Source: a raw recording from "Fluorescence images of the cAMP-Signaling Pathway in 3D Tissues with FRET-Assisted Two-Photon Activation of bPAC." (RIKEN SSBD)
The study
The authors fuse the light-activated adenylyl cyclase bPAC to mTFP1, which absorbs two-photon light and passes the energy to bPAC, so that cAMP production can be aimed at chosen cells in 3D tissue. PKA activity is read with the FRET sensor Booster-PKA in MDCK cysts and mouse liver.

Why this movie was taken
It is one of several cyst recordings made with or without 2pabPAC; this live MDCK (dog kidney) cyst carries the sensor but lacks 2pabPAC. Left: sensor brightness. Right: smoothed acceptor/donor ratio over the baseline median, blue 0.80 through cyan, green and yellow to red 1.35 or more; higher is read as more PKA activity. Channel identity is inferred. Two-photon imaging at 1040 nm, mean of 5 planes 2 µm apart, 0.166 µm/pixel, every 20 s. Frames 1-5: baseline, 0-80 s; 7-26: after local two-photon stimulation, 137-517 s; 28-37: after whole-field one-photon light (inferred blue), 562-742 s. Frames 6 and 27 are black pauses, when light was presumably given; targets, doses and exact times are unknown. Motion and bleaching are uncorrected, so bleaching can shift the ratio slowly.

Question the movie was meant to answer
Without 2pabPAC, does the sensor ratio change after either light stimulus, and if so when and where?

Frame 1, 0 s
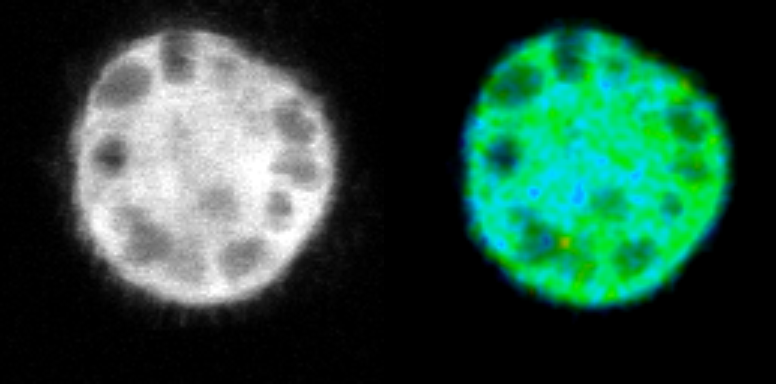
The MDCK cyst is a ball of kidney epithelial cells, which in 3D culture normally polarise with their apical faces toward a lumen and their basal faces toward the matrix. Around ten sensor-poor ovals, mostly near the periphery, are probably nuclei: the "NES" in the file name suggests that Booster-PKA carries a nuclear export signal, which keeps it in the cytoplasm. The centre is filled with sensor signal, so no open lumen is evident; the cyst may be solid here, or the projected planes may pass through cytoplasm above or below a lumen.

In these cells, adenylyl cyclase makes cAMP, which frees PKA's catalytic subunits, while phosphodiesterases and phosphatases oppose the signal. When PKA phosphorylates the sensor's substrate peptide, a phosphopeptide-binding domain captures it, the sensor folds, and FRET rises. Lacking 2pabPAC, these cells have no introduced light-driven cyclase, so the experiment asks whether light alone alters PKA activity or the sensor itself.

Now, before either stimulus, the cyst appears to be at rest: the ratio stays close to baseline throughout, with no cell standing out as active. The fine mottling, slightly lower toward the centre, is finer than single cells and probably mostly measurement noise, especially over the dim nuclei.

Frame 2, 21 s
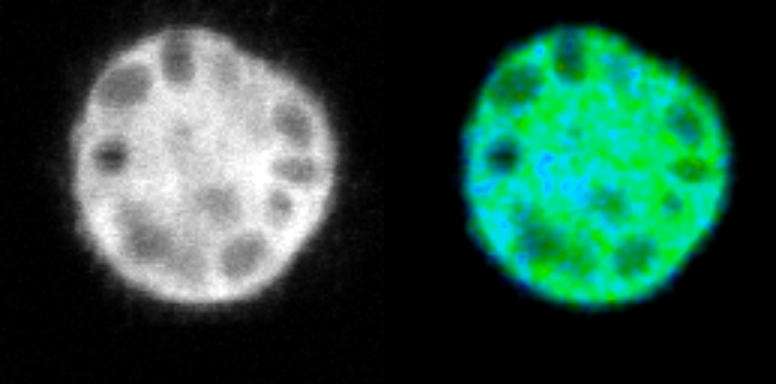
The cyst stays at rest: the Booster-PKA ratio remains close to baseline and no cell departs from its neighbours, as expected if cAMP production and breakdown, and phosphorylation and dephosphorylation of the sensor, are in balance. A steady ratio shows only that the net result is constant; it does not mean that PKA is silent.

The small high and low patches have reshuffled, and the isolated high spot beside a peripheral nucleus at 0 s is gone. Such patches do not follow cell outlines, which supports the earlier reading of noise. The slightly lower ratio in the cyst interior persists, so that part may be a stable difference, either in resting PKA activity or in how the two emission channels are collected through the tissue.

The probable nuclei keep their places and remain sensor-poor, so neither cell arrangement nor sensor localisation has visibly changed. The 1040 nm imaging itself causes no obvious response over this single interval.

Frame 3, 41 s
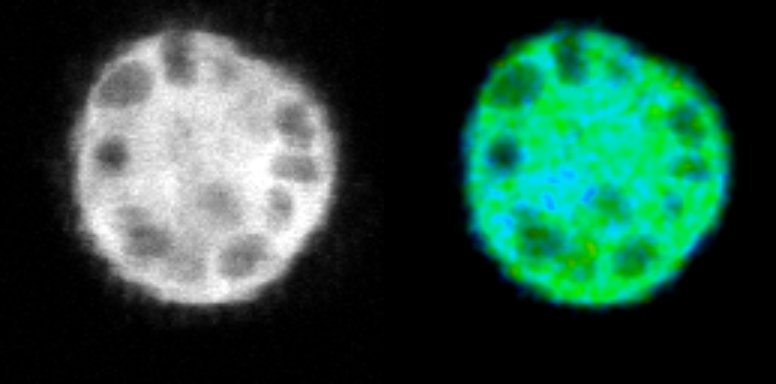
The cyst remains at rest, with no cell or group of neighbours showing a sustained rise or fall in the Booster-PKA ratio. In MDCK monolayers, a cell can spontaneously release prostaglandin E2 and raise PKA activity in the cells around it. Such an event here should lift the ratio across whole adjoining cells and outlast one 20 s interval. Instead, the few higher specks, including those beside the nuclei at one edge of the cyst, are smaller than a cell and newly placed, so they still read as noise.

The interior keeps its slightly lower ratio for a third frame while the fine patches within it shift, which strengthens the view that this is a stable difference, though not that its cause is PKA. The probable nuclei also hold their positions and stay sensor-poor. After about 40 s, repeated 1040 nm imaging has therefore produced no clear PKA response, and bleaching has not visibly pulled the ratio in one direction.

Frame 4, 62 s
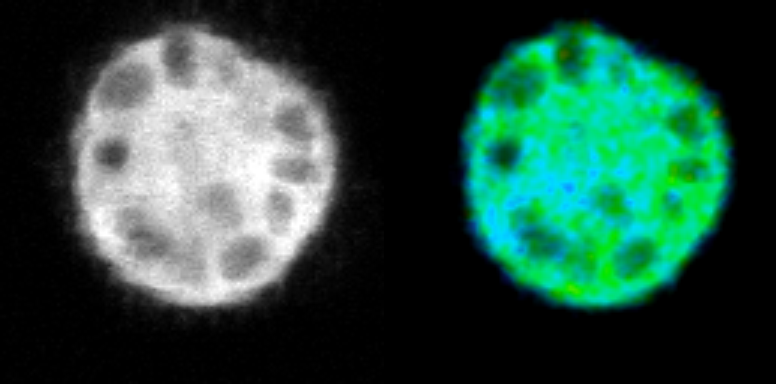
The cyst is still at rest: over this interval no whole cell gains or loses Booster-PKA ratio beyond the frame-to-frame flicker, so the balance that sets sensor phosphorylation is probably unchanged. The faintly raised patch between two nuclei near the cyst edge at 41 s has mostly faded, and other specks appear elsewhere. Neither pattern fills a cell, as a local burst of PKA activity would be expected to.

The lower-ratio zone is off-centre: it runs from the interior beside the small dark body to the cytoplasm between a pair of peripheral nuclei and the cyst margin. That outer part stands out now, but it was already low at 0 and 21 s and was only briefly less so at 41 s, so this is flicker on a standing difference and not a new fall in PKA activity.

That nuclear pair and the innermost nucleus are slightly better outlined, probably because the cells or the focus shifted a little. The nuclei otherwise keep their places and stay sensor-poor.

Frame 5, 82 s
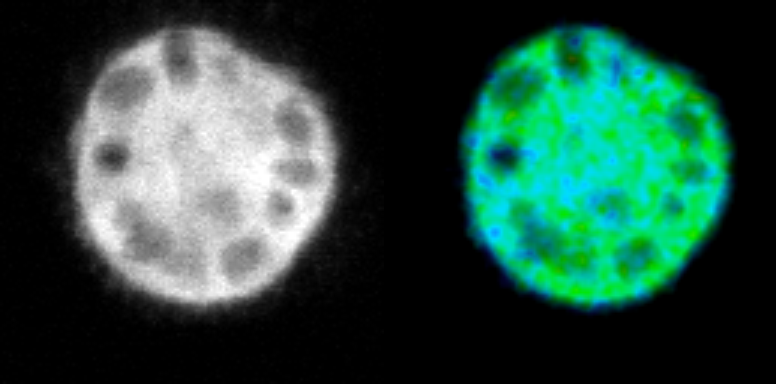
The cyst reaches the end of its baseline still at rest. No whole cell departs from its neighbours in Booster-PKA ratio, so about 80 s of 1040 nm imaging has not visibly activated PKA. This resting pattern is the reference for the coming two-photon stimulus: a convincing response should fill cells and persist across frames.

The whole cyst has, however, slipped by about 1% in ratio since 0 s, with a similar loss of sensor brightness. A fall shared by every region, before any stimulus, is more likely bleaching by the imaging laser than a loss of PKA activity. It also explains why low patches now look more widespread. The interior still sits about 2–3% below the outer cytoplasm, as it has in most baseline frames, so that difference is stable even though its fine borders flicker. Inside the innermost nucleus, the ratio has changed in small specks, as expected where little sensor is present and noise dominates.

One small peripheral nucleus looks rounder and more compact, probably because it or the focus shifted slightly. The overall cell arrangement is unchanged.

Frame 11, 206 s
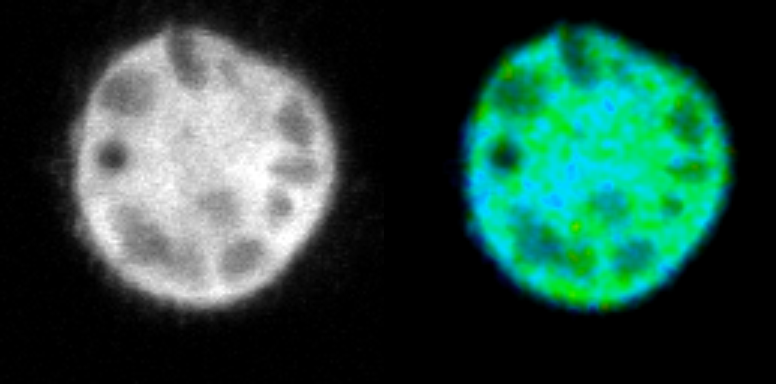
The cyst shows no PKA response to the two-photon stimulus presumably given during the pause. In the five frames since then, spanning about 80 s, no cell or patch of neighbours develops a sustained rise in the Booster-PKA ratio, and the ratio resumes after the pause where it stopped. In matched cysts carrying 2pabPAC, targeted cells lit up as whole cells, by roughly 15–20%, in the first frame after this pause, so the response window has been covered. Here, high specks near the peripheral nuclei appear and vanish between frames, as they did at baseline. This fits cells without 2pabPAC, although the unknown target and dose limit how strong a negative this is.

The whole cyst continues its slow decline, now a little over 1% below the baseline average. It is small, smooth and shared by interior and rim, as bleaching would be, and the interior keeps its standing low bias.

The nuclei remain sensor-poor. The peripheral nucleus that has abutted the cyst margin from the start now leans: its inner end has slid sideways by about 1 µm since the end of baseline, while its outer end still touches the margin. The other nuclei hold their places, so this cell may be starting to shift its nucleus; two neighbouring nuclei that look joined are only blurred together.

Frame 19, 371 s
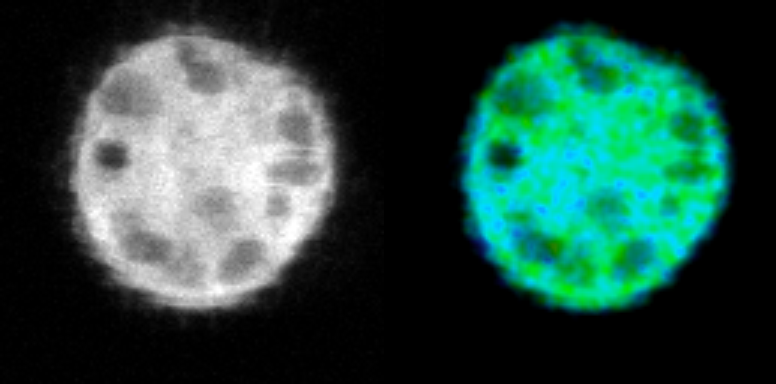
The cyst still shows no PKA response about four minutes after its first post-stimulus frame. No cell or group of neighbours holds a raised Booster-PKA ratio, so a delayed or slowly spreading cAMP rise now looks less likely too. Low patches scattered through the interior shift between frames, but beneath them the ratio of the whole cyst has kept slipping and is now about 1.5% below its baseline average, with sensor brightness falling as well. A smooth loss shared by all cells fits bleaching better than falling PKA activity, which would more naturally differ from cell to cell.

One nucleus is on the move. The elongated nucleus at the notch has slid sideways along the cyst wall by roughly 2–3 µm since 206 s. Its bulk has widened and lies to one side, its outer end has thinned to a neck that still points back to the margin, and a thin rim of cytoplasm is closing over the former notch. Its inner end is hardly deeper than before. The change builds over many frames while most other nuclei keep their places, so local movement or reshaping of this cell is likelier than drift of the whole cyst.

The small round body remains much darker than the nuclei, so it may instead be a vacuole or small lumen.

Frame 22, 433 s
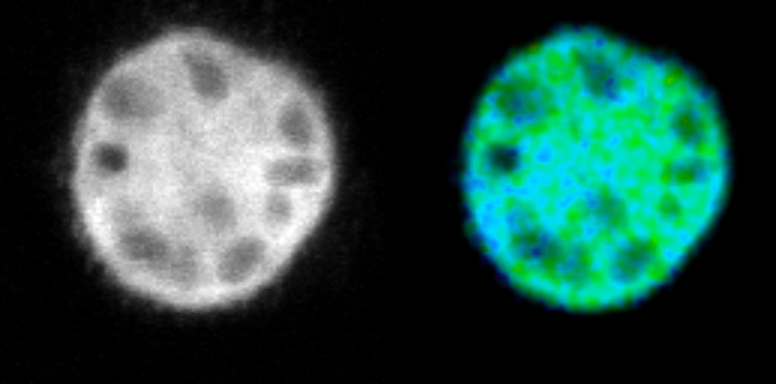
The cyst still shows no rise in PKA activity about five minutes after its first post-stimulus frame, as expected if these cells lack a light-driven cyclase. Raised specks around the peripheral nuclei change from frame to frame, and none grows to fill a cell. The interior beside the small dark body stays low across all four frames, but by the same few per cent relative to the rest of the cyst as at baseline. What has changed is the level of the whole cyst, now about 2% below its baseline average. The low area looks larger because everything has slipped together, which fits bleaching on top of a fixed difference and gives no sign that PKA activity is falling in particular cells.

The nucleus at the former notch continues its displacement. The thin neck that tied it to the margin at 371 s shortens, leaving a tilted, pear-shaped oval beneath a thicker rim of cytoplasm, and its inner end begins to sink deeper into the cyst. The steady direction over successive frames suggests that the nucleus is being moved or its cell is reshaping; a changing tilt in depth could contribute. The other nuclei keep their arrangement.

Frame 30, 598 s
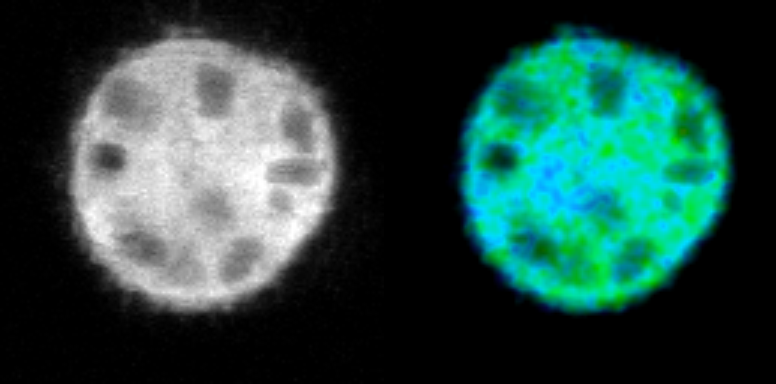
The cyst shows no PKA activation after the whole-field light presumably given between 517 and 562 s. In the three frames since, spanning about 40 s, no cell or group of cells sustains a raised Booster-PKA ratio. Whole-field light should have reached every cell, so this negative depends less on aim than the two-photon one. Matched cysts carrying 2pabPAC rose across the whole cyst by about a quarter in the first frame after this light, so a comparable response would already be visible; only a slower or much weaker one remains open. The sensor itself also shows no ratio jump or sudden dimming across the pause. That fits its design: Booster is a red-shifted sensor made to be compatible with blue-light tools (Watabe et al. 2020, cited in PMC10945702).

The interior keeps its standing low bias, and its fine low patches near the innermost nucleus were present at 515 s, so the whole-field light did not start them.

The nucleus at the former notch has finished turning upright. Since 433 s it has moved about 3 µm farther into the cyst, the outer neck has gone, and 3–4 µm of cytoplasm now separates it from the margin. Much of this happened before the pause, so the whole-field light did not trigger it.

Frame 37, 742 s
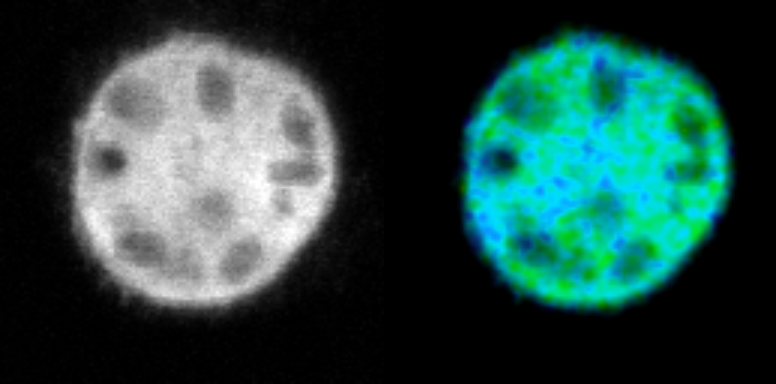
The cyst ends the recording with no visible PKA activation, about three minutes after the first frame following whole-field light. Across these frames, no cell or group of neighbours holds a raised Booster-PKA ratio, which makes the slower response left open at 598 s less likely. The higher specks over the upper peripheral nuclei, strongest at 721 s, fade by 742 s and sit where the sensor is scarce, so they are probably noise. The slow decline continues in all regions: the ratio of the whole cyst ends about 4% below its value at 0 s, and sensor brightness about 7% lower. The loss is gradual and unbroken by either stimulus, so bleaching by repeated imaging is its likeliest cause.

The nuclei stay sensor-poor and hold their places, including the one at the former notch, which has now settled below the rim. The light has caused no obvious cell damage or sensor relocation.

For the movie's question, neither stimulus visibly raises the ratio without 2pabPAC. This supports attributing responses in matched 2pabPAC cysts to the cyclase, though no activator such as forskolin is shown here to prove that this cyst's sensor could respond.

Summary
This MDCK cyst reports PKA activity through cytoplasmic Booster-PKA. Cyclase-made cAMP frees PKA's catalytic subunits, sensor phosphorylation raises FRET, and phosphodiesterases and phosphatases oppose the rise. Without 2pabPAC, the cells have no introduced light-driven cyclase.

During baseline (0–80 s), ratio specks reshuffled without filling cells, as expected of a resting cyst read with noise. After the pause presumed to contain two-photon stimulation (137–517 s), no cell or neighbouring group held a higher ratio. The same was true after whole-field light (562–742 s). The ratio of the whole cyst fell smoothly by about 4% and sensor brightness by about 7%. The fall began in the baseline and shows no step at either pause. Two other cysts without 2pabPAC fell more, by 11–12%, and followed the number of images taken better than elapsed time, so bleaching is the likeliest cause. The interior stayed 1–3% below the rim throughout.

The nuclei stayed sensor-poor and mostly in place. The exception is the nucleus at the former notch, which slid along the cyst wall, lost contact with the margin and ended deeper.

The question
Neither stimulus produced a visible, sustained rise in Booster-PKA ratio anywhere in the imaged cyst. The two-photon negative rests on 137–517 s, the whole-field negative on 562–742 s, both judged against 0–80 s. The only lasting ratio change is the slow, shared decline. Three 2pabPAC cysts from the same series show what a response looks like: targeted cells rose by roughly 15–20% in the first frame after two-photon light, and the whole cyst by 23–31% after whole-field light.

The movie answers largely: it excludes responses of that size, and a sustained rise above about 4% across a whole cell should have shown. Noise and drift could hide less, and a transient confined to the pauses would be missed. The two-photon target and both doses are unknown, no forskolin step proves this sensor responsive, and it is one cyst, though two other control cysts also stayed without a rise.

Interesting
1. The nucleus at the notch moves about 8 µm, roughly its own length, at about 1 µm per minute. Most of this is sideways along the wall; it sinks only about 3 µm inward, mainly after 400 s. A slight shift is already present in the baseline, and it stops soon after the second pause. Its nearest neighbour shifts about 2 µm and the others less, while the cyst outline keeps its size, so drift of the whole cyst is unlikely. Nuclear migration before mitosis, cell rearrangement or a tilting cell could explain it. I am confident of the displacement, unsure of the cause. Test with nuclear and membrane markers in full z-stacks, with unstimulated controls.

2. The small peripheral round body stays darker than the nuclei throughout. It may be a vacuole or a small, misplaced lumen. I am confident that it persists, but not of its identity. Test with DNA dye, podocalyxin and ZO-1 staining.

3. Sensor-filled cytoplasm and a probable nucleus occupy the interior, with no open lumen visible. Four of five other cysts examined, imaged the same way, show an open lumen; the fifth is largely filled with cells. This cyst may therefore be immature or incompletely polarised, which could alter its cAMP signalling. I am moderately confident, because five planes are averaged. Test with z-stacks and apical markers, then compare forskolin responses in solid and hollow cysts.

